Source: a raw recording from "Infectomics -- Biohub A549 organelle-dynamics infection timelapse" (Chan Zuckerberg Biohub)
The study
Live A549 human lung adenocarcinoma cells carrying fluorescent reporters were filmed in 3D on Mantis, a combined label-free and light-sheet microscope, under three conditions: uninfected (well B2), dengue virus at MOI 5 (B3) and Zika virus at MOI 5 (B4). The collection records organelle dynamics during infection.

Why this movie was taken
It is one of 81 fields from the Zika well, not chosen for what it shows. Left: fluorescence, green = CAAX-mScarlet (plasma membrane), magenta = H2B-IFP (nucleus). Right: label-free phase of the same field, one plane. There are 11 frames, 120 min apart, from 5 h to 25 h after infection (taking the archive's 'hours post perturbation' as the first frame); 0.260 µm per pixel. No channel reports which cells are infected. Fluorescence is a projection that may not span the cells' whole depth, shown with gamma 0.7 and fixed contrast; the brightest parts can saturate. Bleaching, drift and focus are uncorrected. Events shorter than 2 h can be missed. Fields of one well can overlap, so they are not independent replicates.

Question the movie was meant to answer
What, if anything, changes in the cells' shape, membrane, nuclei, number and phase texture between 5 and 25 h after Zika virus was added, and does it differ from uninfected and dengue fields?

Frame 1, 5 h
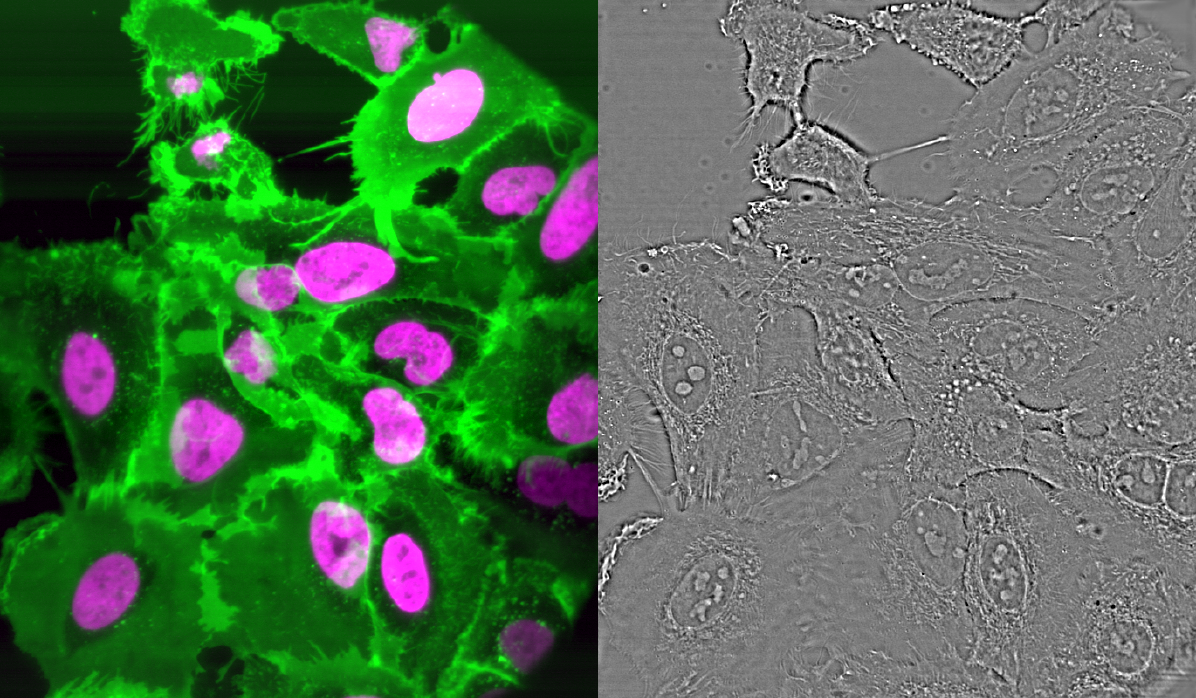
These are A549 cells, a lung adenocarcinoma line that spreads as a flat, loosely epithelial sheet. Lipid-anchored CAAX-mScarlet marks the plasma membrane and H2B-IFP the chromatin, while phase contrast adds nucleoli and cytoplasmic granules. Zika virus is known to enter by endocytosis, release its RNA from acidified endosomes, and translate and copy it on remodelled ER, often near the nucleus. At 5 h, cells that took up virus would probably be in early translation and replication, before most progeny release. The movie asks whether that hidden programme later alters cell form, nuclei or survival.

For now most of the sheet looks viable: the cells are broadly spread, their margins overlap and interdigitate, and their nuclei are smooth ovals with distinct nucleoli. Filopodia and tapering membrane processes reach from cells beside the open space, suggesting active edges or recent retraction. Two cells there are smaller, with ruffled, spiky membrane, coarse phase texture and small, irregular H2B signals; they may be stressed, though a projection that cuts through part of the nucleus could contribute. One kidney-shaped nucleus and a large one with a small bud fit the nuclear irregularity common in cancer lines. None of this identifies infection, so it serves as the baseline.

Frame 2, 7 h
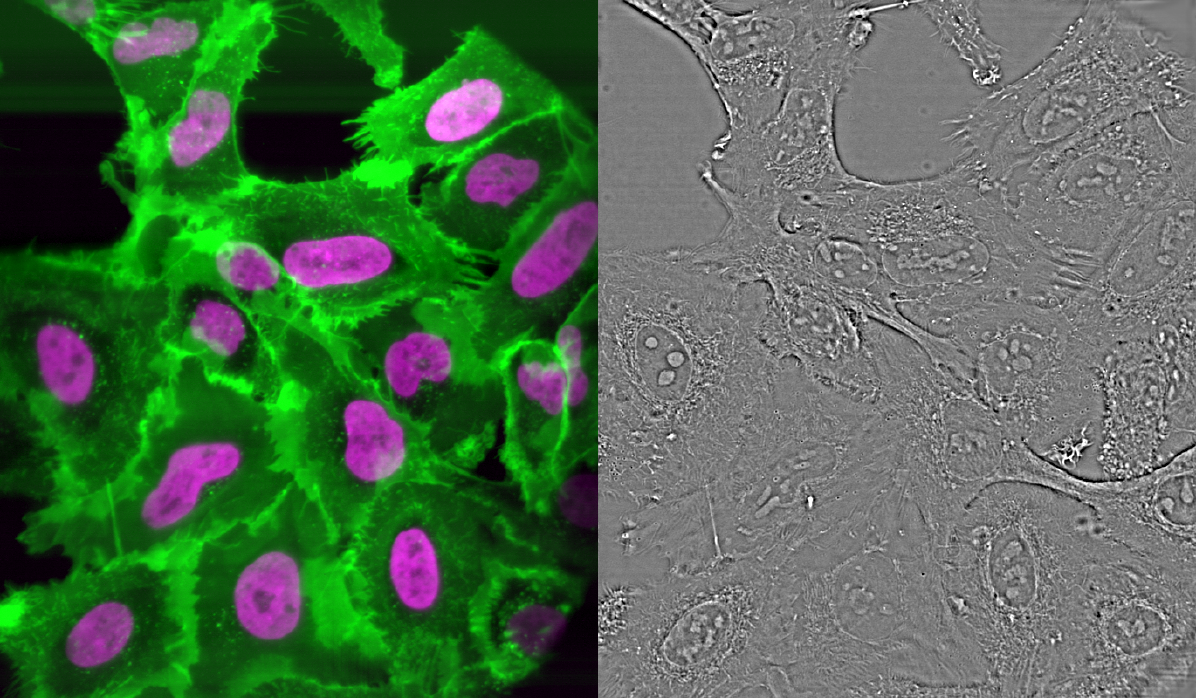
The cells are actively remodelling their adhesions and edges, and the sheet remains motile and alive. Where two small, ruffled cells stood beside the open space, two spread cells now show larger, smooth oval nuclei. If they are the same cells, which two-hour sampling cannot prove, they have respread, so my suggestion of stress looks weaker; recent division is another possibility. They join the sheet through smooth, concave free edges, the shape expected when contractile actin pulls between anchored points.

The neighbouring large cell has withdrawn its thick tapering process, and its nuclear bud is no longer visible. Elsewhere one oval nucleus has become elongated and waisted, probably squeezed or stretched as its cell moves. Toward the opposite side, a narrow, granular cell with a lobed nucleus now borders a small gap, perhaps after local retraction. Several H2B signals are dimmer, which bleaching could explain. Nothing here is specific to Zika; migrating uninfected A549 cells would do the same.

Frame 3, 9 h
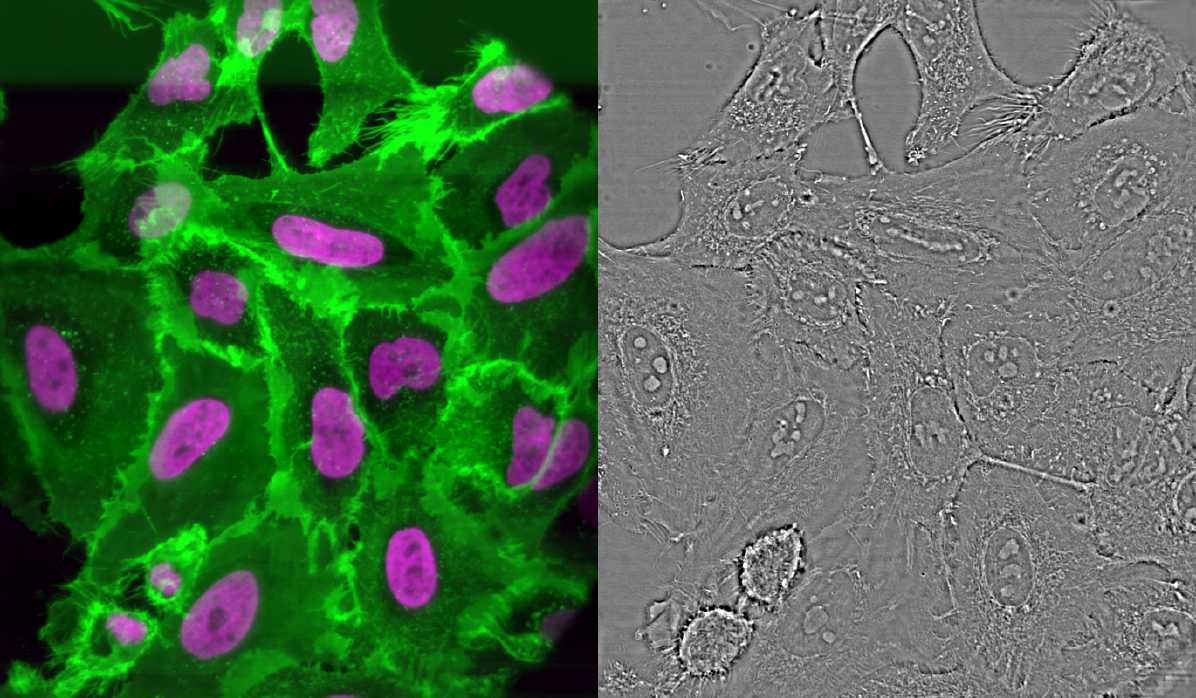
One cell near the sheet's lower edge has probably just divided. Where a spread cell with an oval nucleus lay at 7 h, there are now two adjoining, rounded, phase-rough cells of similar size, each with a small, compact H2B signal and ruffled membrane. That fits daughters that have separated but not yet flattened or decondensed their chromatin. Mitosis itself fell between frames, and two dying cells could look similar, so respreading would be the test. The resemblance to the small pair at 5 h, replaced by spread cells at 7 h, makes recent division a better reading there than stress.

Elsewhere the sheet is closing its spaces: the granular cell beside the small gap has spread and the gap has filled, leaving a taut strand. The waisted nucleus is a smooth oval again, so its distortion was reversible, probably mechanical. At the open space, long parallel filopodia or retraction fibres link neighbours. Continued migration and probable proliferation show no recognisable Zika effect yet.

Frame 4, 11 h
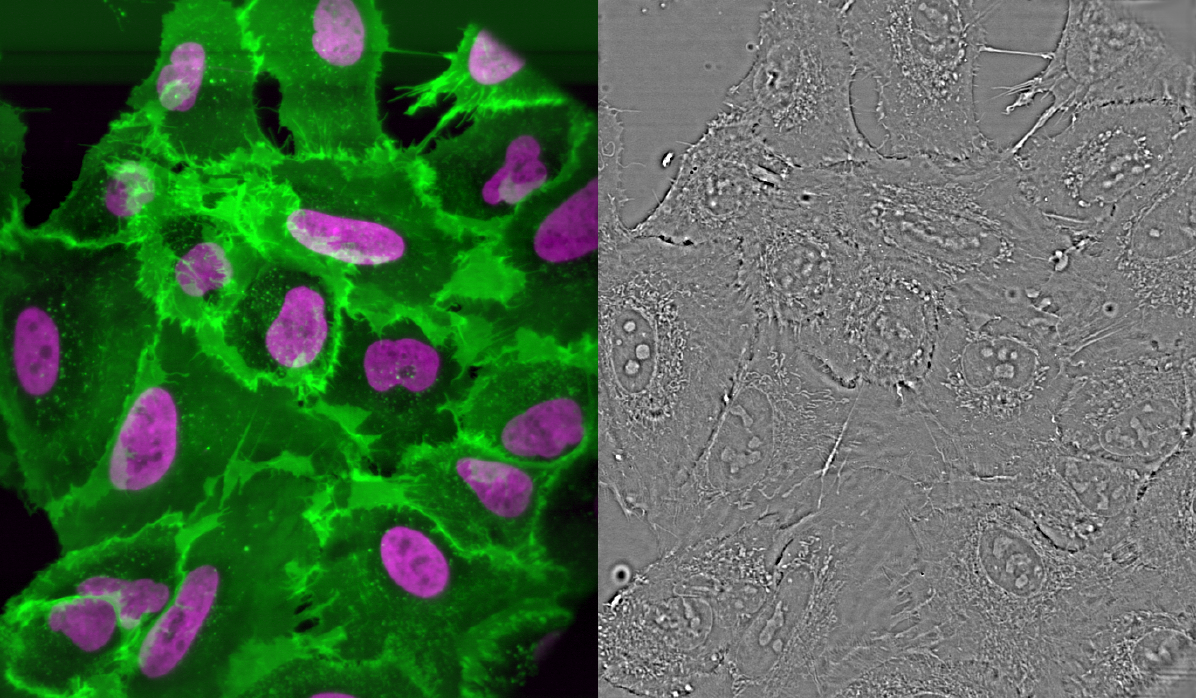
The probable daughters near the sheet's lower edge have respread, which is the test I proposed: in place of two rounded, phase-rough cells there are flatter, joined cells with larger, though still irregular, H2B-marked nuclei and visible nucleoli. That favours completed division over death, although mitosis itself was not seen. The neighbouring oval nucleus has narrowed, perhaps squeezed as they flattened.

In the middle of the sheet, one cell has probably migrated between its neighbours. Its nucleus moved by more than its own length, and its long body became compact and fringed with filopodia, so it likely released its rear and rebuilt its contacts. CAAX-mScarlet ruffles now cross the edge of the elongated nucleus, consistent with overlapping lamellae.

At the open space, broadening lamellae have nearly closed one gap, while the cell opposite has withdrawn, leaving thin tethers; the parallel fibres at 9 h were therefore probably retraction fibres. The sheet remains motile, without a recognisable Zika effect.

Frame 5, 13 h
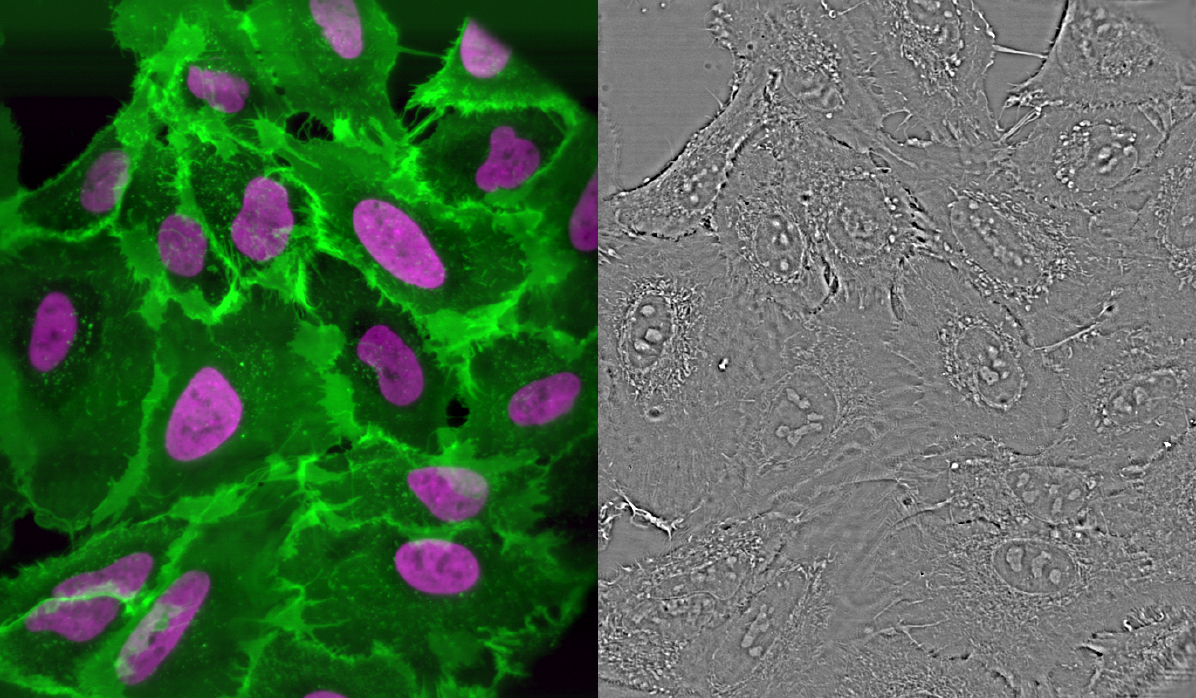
The compact cell in the middle of the sheet is still crawling: its waisted nucleus has moved well over its own length to lie beside a smaller neighbour. Its fringe has become long spikes, densest on the side it came from, which fits retraction fibres left as the rear peels off. As it moved away, the elongated nucleus next to it became a broader oval and lost the ruffles over its edge. That supports overlapping lamellae and suggests that neighbours had been squeezing it.

The kidney-shaped nucleus has turned and lengthened from about 21 to 23 µm, but its notch is scarcely deeper than at 11 h and shallower than at 5 h. CAAX-mScarlet puncta lie near the hollow, probably endosomal or Golgi membranes near the centrosome. In other work, Zika replication membranes gather beside the nucleus around the centrosome and Golgi (PMC8699624), but a more deeply notched nucleus was already there at 5 h, so this is not evidence of infection.

Lamellae have further narrowed the upper gap, while a small hole has opened beside the kidney-nucleus cell. The probable daughters keep flattening. I see no dying cell or clear Zika effect.

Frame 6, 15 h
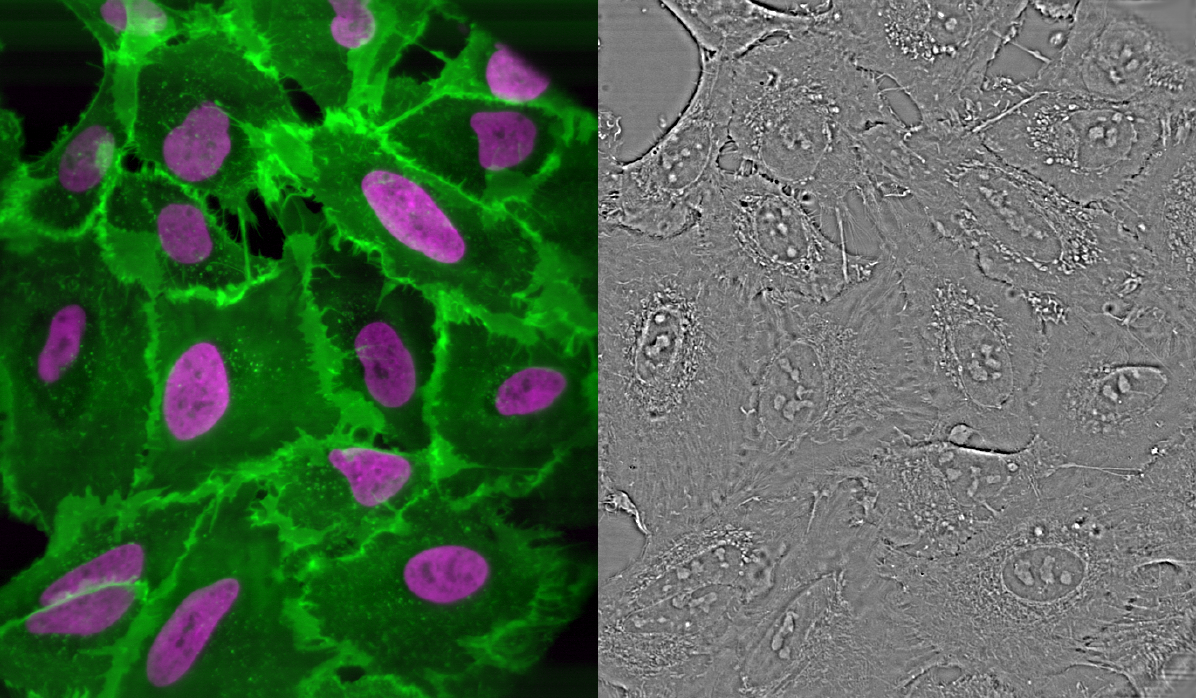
The waisted-nucleus cell has crawled on past its smaller neighbour, taking its nucleus another length or so toward the upper open space, and the sheet has torn locally behind it. A new gap there is spanned by fine CAAX-mScarlet strands and one long straight fibre also visible in phase. This supports the retraction-fibre reading: the rear peeled away while old attachments held, faster than neighbouring lamellae could cover the ground. The elongated nucleus beside the gap has narrowed again, so neighbour pressure alone may not set its shape; tension along its own cell is another possibility.

The kidney-shaped nucleus has partly unbent and its nearby puncta are less gathered, which favours a changing mechanical load over a fixed indentation. The hole beside that cell has closed, while a nucleus below has shifted and grown a blunt beak, probably squeezed during migration. Nucleoli persist, and I see no clear death or Zika-specific change.

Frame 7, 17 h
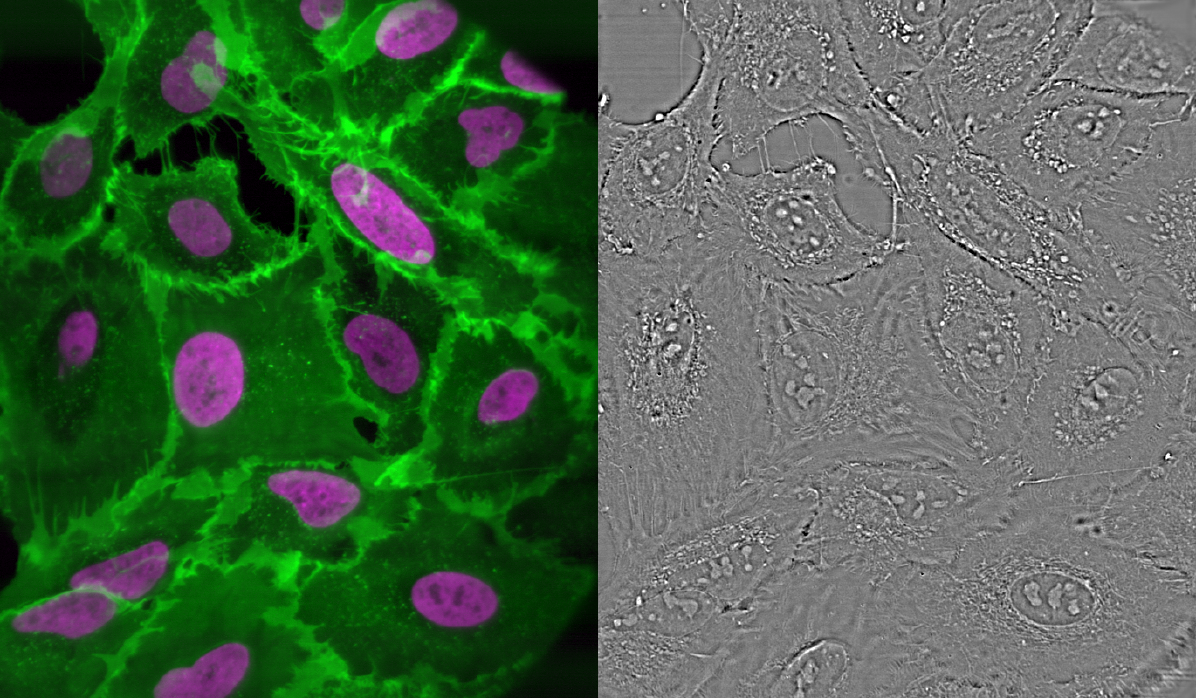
The waisted-nucleus cell keeps crawling toward the upper open space. Its nucleus has moved most of another length, the gap behind it has roughly tripled, and the old straight fibre is gone. The smaller neighbour now faces the gap with a smooth concave edge, tied across it by fine CAAX-mScarlet fibres. The local tear has therefore outpaced lamellar filling, probably because contractile edges are holding it open.

The elongated nucleus beside it has shifted, with its cell borders drawn close and membrane overlapping its tips; squeezing and axial tension could both act on it. A nearby notched nucleus has become deeply lobed, while the beaked one has moved and lost part of its beak. The hole by the kidney-nucleus cell has reopened, so its closure was temporary.

On the opposite side, one nucleus shows a shorter H2B signal with a faint tail. Its nucleoli still sit in a flat, spread cell in phase, and its H2B is no brighter than before, as condensing chromatin would make it. The projection has therefore probably missed part of a healthy nucleus; stress is the less likely reading, and nothing here identifies infection.

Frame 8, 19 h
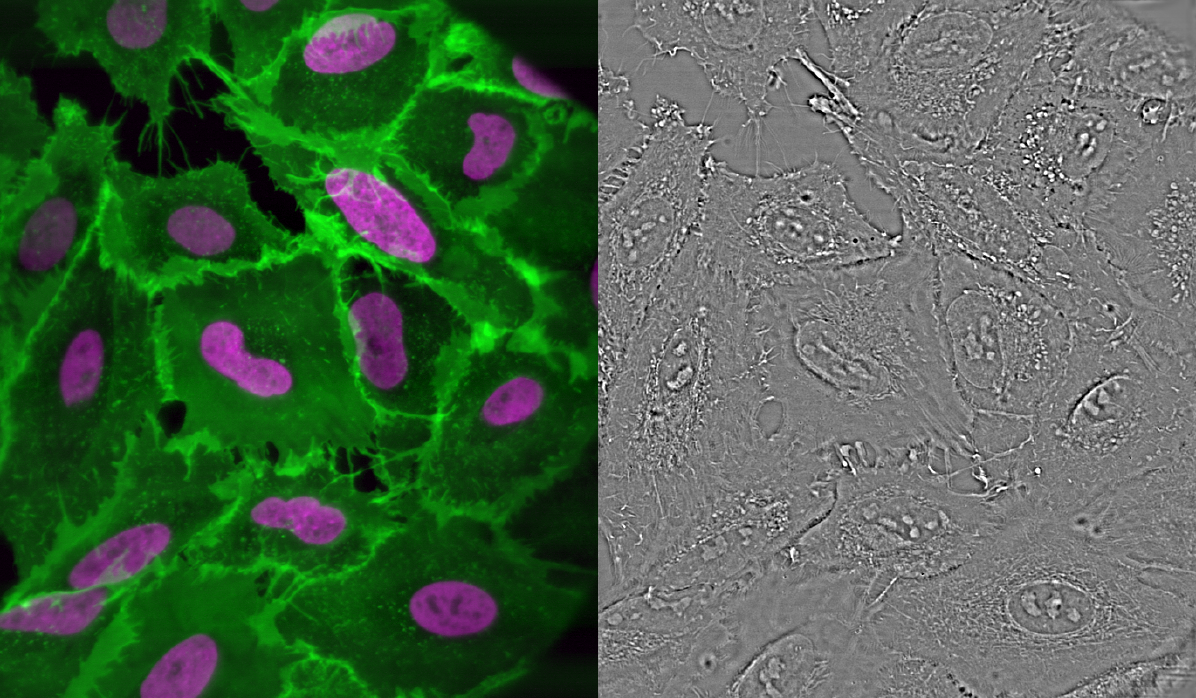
The broad central cell is reorganising around one side of its nucleus. The smooth oval H2B-marked nucleus has folded into a deep kidney shape, about 29 µm long, with CAAX-mScarlet puncta and phase-granular cytoplasm in the hollow. That texture already lay on the same side while the nucleus was oval, so the fold closed around an existing organelle-rich zone, probably centrosome, Golgi/endosomes and mitochondria. In other work on A549 cells, Zika replication vesicles also cluster beside the nucleus at the microtubule-organising centre (PMC13288479), and the viral compartment can form around the centrosome and Golgi (PMC8699624). An infected pocket and a centrosomal one could thus be the same place, and this remains the best candidate so far. Still, this nucleus was waisted at 7 h and recovered, and the cell is pulling in its lower margin, opening gaps crossed by fibres, so mechanical load explains the fold as well. Two neighbouring nuclei have become indented or waisted too.

The waisted-nucleus cell has crawled farther away, trailing branched retraction fibres, and its gap now joins the upper open space. The nucleus that looked compact and tailed is a full, smooth oval again with clear nucleoli, as expected if the projection had missed part of it. I see no clear death.

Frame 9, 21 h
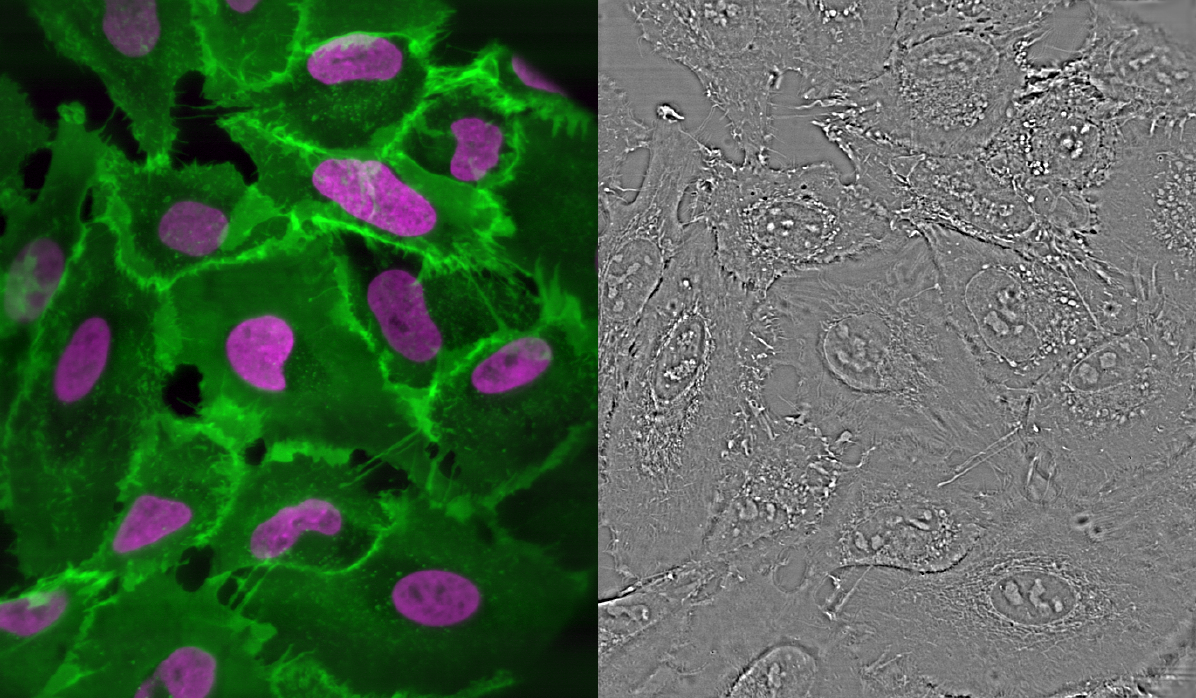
The central cell's nucleus has recoiled from a long, deep kidney of about 29 µm into a compact, comma-like body about 20 µm long with a shallower notch. So fast a change fits shifting cytoskeletal load and weakens the idea of a fixed viral indentation, although the nucleus is still less smooth than at 17 h. CAAX-mScarlet puncta still lie beside the notch, probably endosomes or Golgi near the centrosome; a Zika compartment built around the centrosome would sit in the same place. The hole beside the cell has widened about threefold.

The cell whose notched nucleus was deeply lobed at 17 h is contracting: its margin has drawn in to a dense, spiky fringe, its cytoplasm is coarsely granular in phase and its nucleus is now notched on opposite sides. Retraction is the simplest reading; early stress is possible. Meanwhile, a cell above the upper open space has extended down to meet the smaller neighbour, dividing and narrowing the space. Near the lower margin, the overlapping nuclei of the two probable daughters have separated, one becoming wedge-shaped, as a gap opened nearby. I see no clear death.

